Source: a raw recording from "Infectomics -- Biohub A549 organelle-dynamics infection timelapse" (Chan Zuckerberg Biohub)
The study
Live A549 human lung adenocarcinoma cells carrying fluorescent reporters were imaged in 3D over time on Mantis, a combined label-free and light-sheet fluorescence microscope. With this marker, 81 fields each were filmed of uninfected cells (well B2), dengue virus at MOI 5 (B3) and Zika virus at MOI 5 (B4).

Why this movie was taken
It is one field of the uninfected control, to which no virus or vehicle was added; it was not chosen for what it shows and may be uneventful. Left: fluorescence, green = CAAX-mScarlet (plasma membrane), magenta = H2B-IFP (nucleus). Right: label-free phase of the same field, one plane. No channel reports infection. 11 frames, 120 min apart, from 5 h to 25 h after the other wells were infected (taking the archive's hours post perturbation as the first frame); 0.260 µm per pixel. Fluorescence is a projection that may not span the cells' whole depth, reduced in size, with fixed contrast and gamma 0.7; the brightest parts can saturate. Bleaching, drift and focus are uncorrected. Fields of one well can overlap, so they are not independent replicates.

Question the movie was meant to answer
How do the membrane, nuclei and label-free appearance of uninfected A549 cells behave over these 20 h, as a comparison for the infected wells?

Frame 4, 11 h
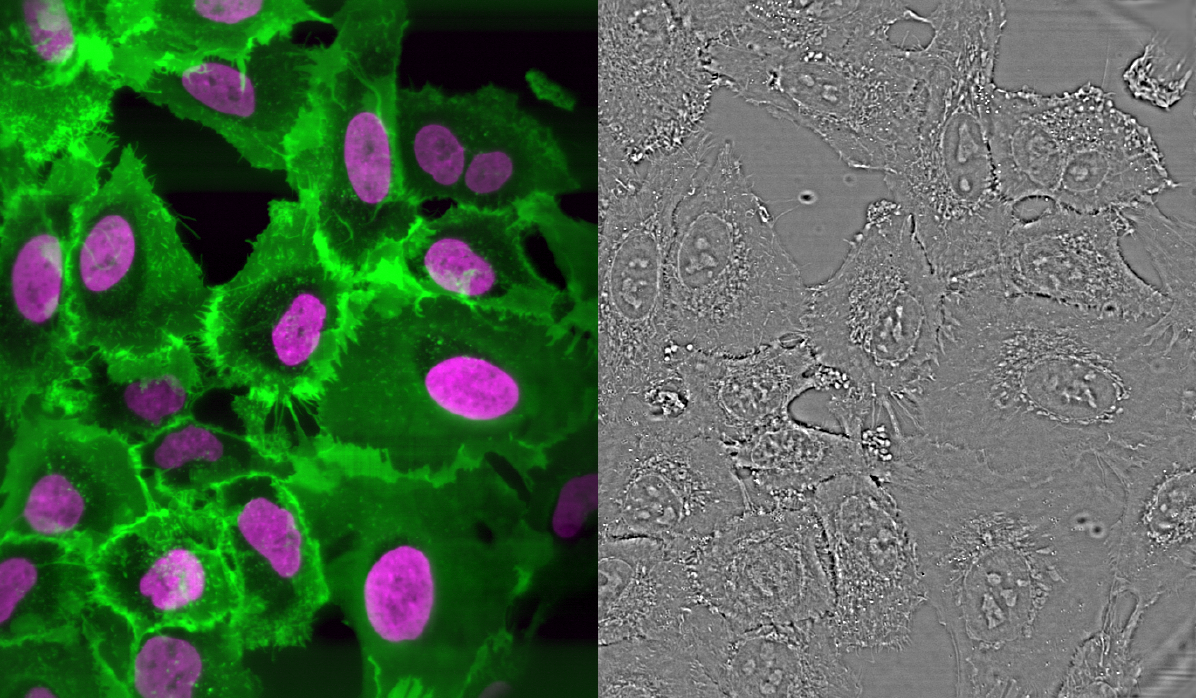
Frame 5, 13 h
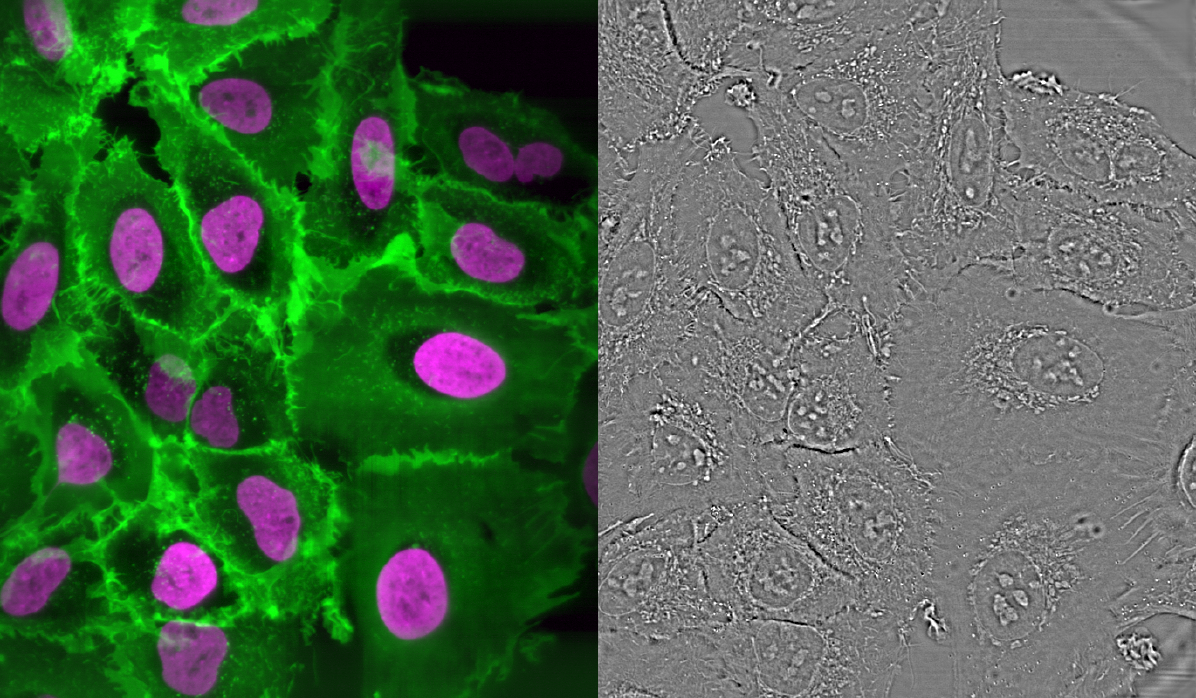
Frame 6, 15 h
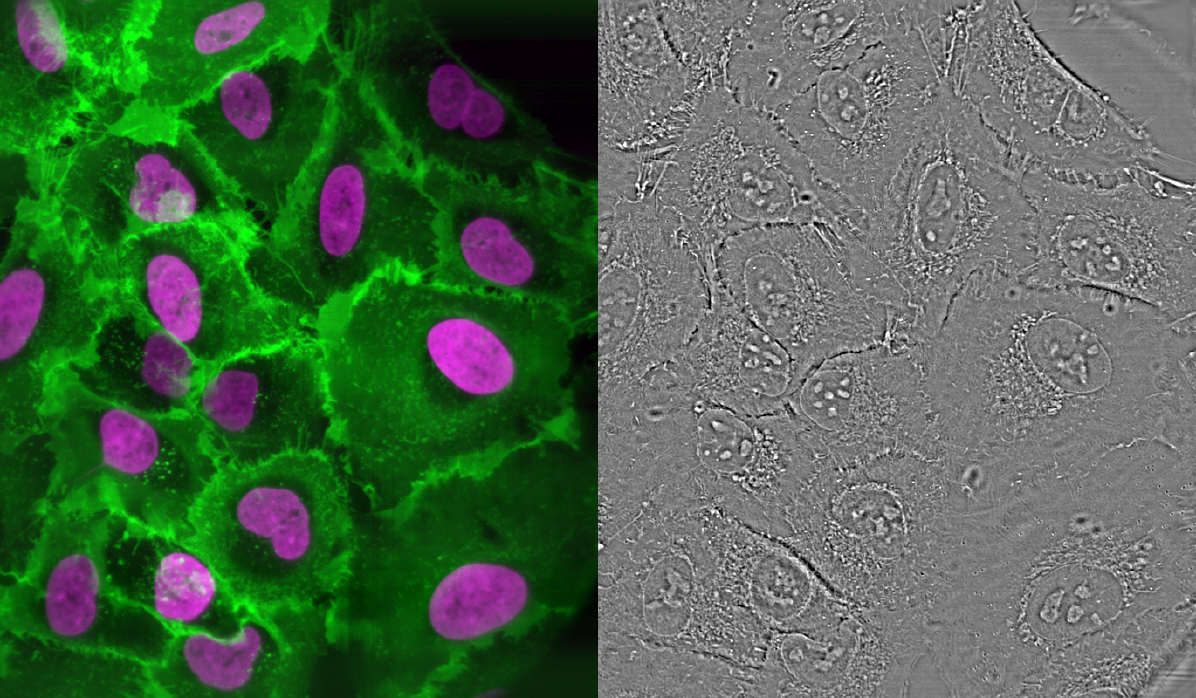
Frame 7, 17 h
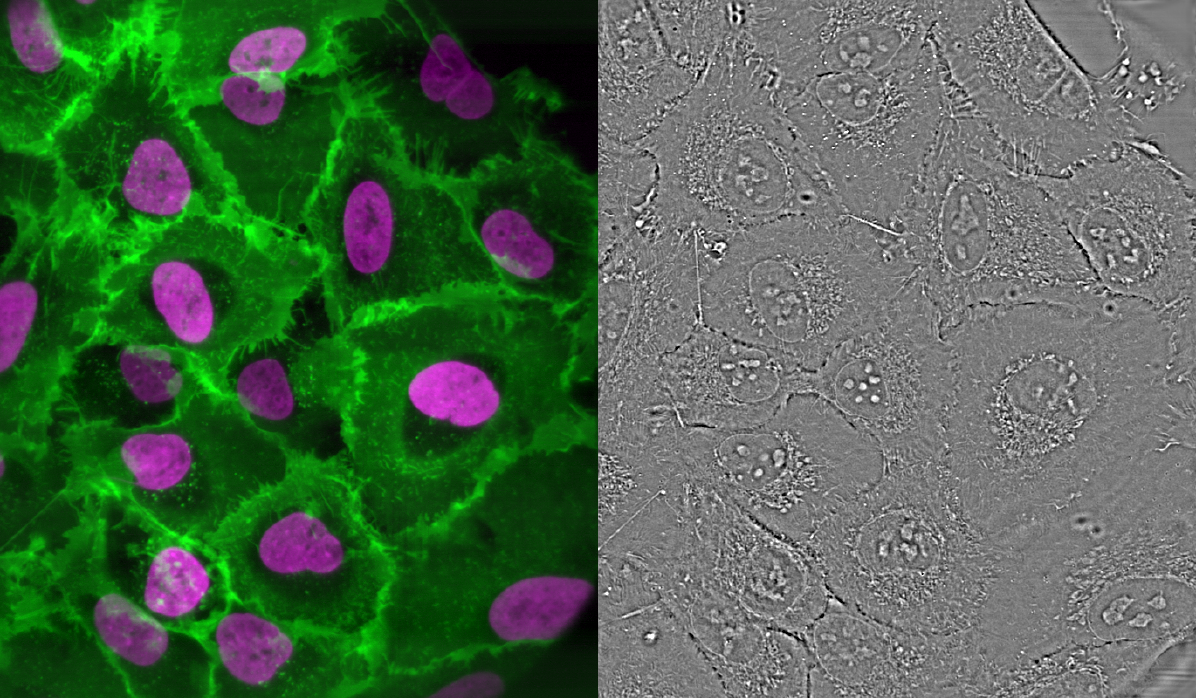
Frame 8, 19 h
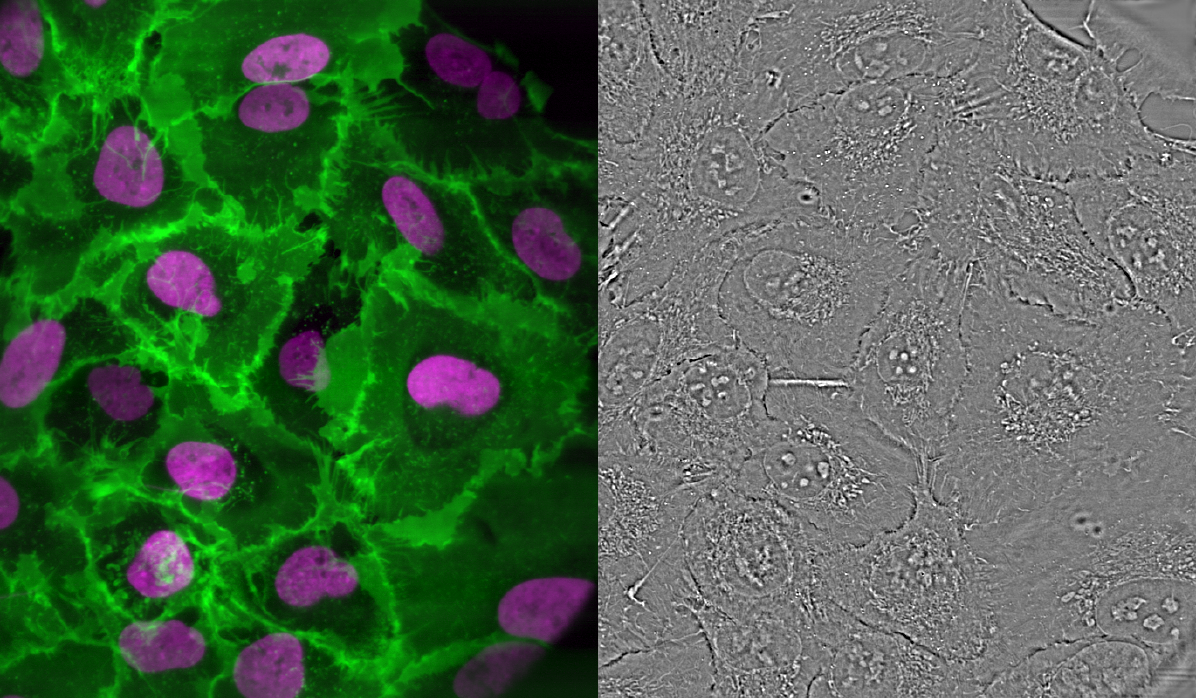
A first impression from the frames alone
An interphase chromatin thread stretches to about 40 µm as its cell crawls, then becomes two opposed stubs. The frames show an H2B-positive thread leaving a nucleus that is drawn to a point at the thread's base. The thread lengthens as the cell moves right, can be followed for about 40 µm at 17 h, and at 19 h is replaced by two separate stubs. Interphase bridges that last for hours and break under actomyosin pulling are known in other human cells (PMC7347108). Breakage is inferred here; so is the origin in the probable unseen division at 5-7 h. In an uninfected control it gives a natural case in which bridge length, cell speed and breakage could be compared.

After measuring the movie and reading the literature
DNA thread stretches between two nuclei, then breaks
In one spot of an untreated cancer-cell culture, a thread of DNA stretched from a crawling cell's nucleus for at least six hours and was then replaced by two separate tails, one on each of two nuclei, as if it had snapped.

One DNA thread between interphase nuclei, in one of six movies, lengthens and then gives way to two tails. The limits come first. The intact thread was never in view end to end, no anaphase was filmed, and no thread is detectable at 9 h (p = 0.19-0.33). The proposed birth at 5-7 h rests on one nucleus being followed by two smaller ones. Their H2B adds up (2082 to 1096 + 1014), but a non-dividing neighbour also fell from 2348 to 1014, so the sum proves little. I put that origin at about 0.6; an older bridge to a cell outside the field is the alternative.

What is seen is clear. From 11 to 17 h a thread leaves the pointed base of one nucleus towards the left edge, above random traces in 4 of 4 frames (p = 0.005-0.035). The traced part grows from 7 to 44 µm, all lower bounds. It is thick near the nucleus and faint beyond; it does not measurably thin with time. Membrane bleed-through would give about one eighth of the signal.

At 19 and 21 h the gap is indistinguishable from random traces (p = 0.34, 0.52). A stub remains on each side in 4 of 4 later frames. The second nucleus enters view at 23 h with its stub on a tapered tip. The right stub shortens from 13 to 5 µm, consistent with recoil or withdrawal.

Could the processing produce this? A partial projection could hide a faint connection at 19 h (about 0.07), and gamma and saturation affect the totals, which is one reason I withdraw the H2B argument. They would not create paired stubs that persist for four frames. All five other movies share the processing; none showed such a thread. Bleaching does not explain the loss either, as the stubs stay bright.

Breakage is well supported; its cause is untested. Pulling, a nuclease and abscission would look alike at two-hour sampling without markers. At 17 h a membrane- and phase-visible line follows the distal thread, possibly the canal between daughters (one frame).

The nearest known work, Umbreit and colleagues (PMC7347108), already shows interphase bridges that stretch with migration, live about 10 h and break under actomyosin force into stubs. Intact canals after DNA breakage are also published (PMC12528419). What remains is a spontaneous A549 example with membrane and phase views. It is a good illustration and a caution that uninfected controls can show nuclear tails, not a new phenomenon.

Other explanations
1. Still connected at 19 h but below detection or outside the projected depth: about 0.07. For: the projection may not span the depth, and the thread was also undetectable at 9 h. Against: stubs end inside the field in four frames, and the right one shortens.

2. CAAX bleed-through along a membrane fibre: <0.02. Signal is about 8 times the measured bleed-through, and the left stub has no membrane counterpart at 19 h.

3. Debris outside both nuclei: <0.02. The base is continuous with the nuclear outline.

4. Two unrelated nuclear tails facing each other: about 0.04. The 44 µm thread and the appearance of both stubs in the same interval argue against it, but the intact thread was never seen end to end.

5. Mechanical pulling versus nuclease versus abscission: not distinguishable here. PMC7347108 favours actomyosin force in its own cells.

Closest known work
Nearest: PMC7347108 (opened, passages read). Same: interphase bridges stretch as cells migrate, have a median life of about 10 h, stretch non-uniformly, break and leave stubs. Differs: induced bridges followed with GFP-BAF, including RPE-1; mean length about 150 µm before breakage or mitosis. On patterns limiting extension to <50 µm breakage was nearly blocked; the >44 µm here is a lower bound, so it does not contradict this. Left as new: only a spontaneous example in A549 with membrane and phase channels.

PMC12528419 (opened, passages): tension-distorted daughter nuclei; broken DNA bridges with intact canals in about 70% of RhoA-depleted cells. HeLa/BE cells.

PMC8505897 (opened, passages): bridges break in mitosis or persist to interphase; retraction filmed in mitotic U2OS.

PMC8699595 (opened, passages): review of abscission delay, canal stabilisation and stubs joining daughter nuclei.

PMC4687025 (Maciejowski 2015): could not be opened.

PMC2851613: not opened, abstract only.

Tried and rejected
H2B conservation as proof of the division: withdrawn, because a non-dividing neighbour halves too. A thread at 9 h: not detected. Bleed-through: measured, about 8 times too small. Continuous thread at 19 h: not detected. Thinning with time: not shown. Drift-corrected speed: unreliable. 003003 for the off-field partner: overlaps the wrong side. DNA content of stubs: not attempted. First ridge detector failed and was rewritten.

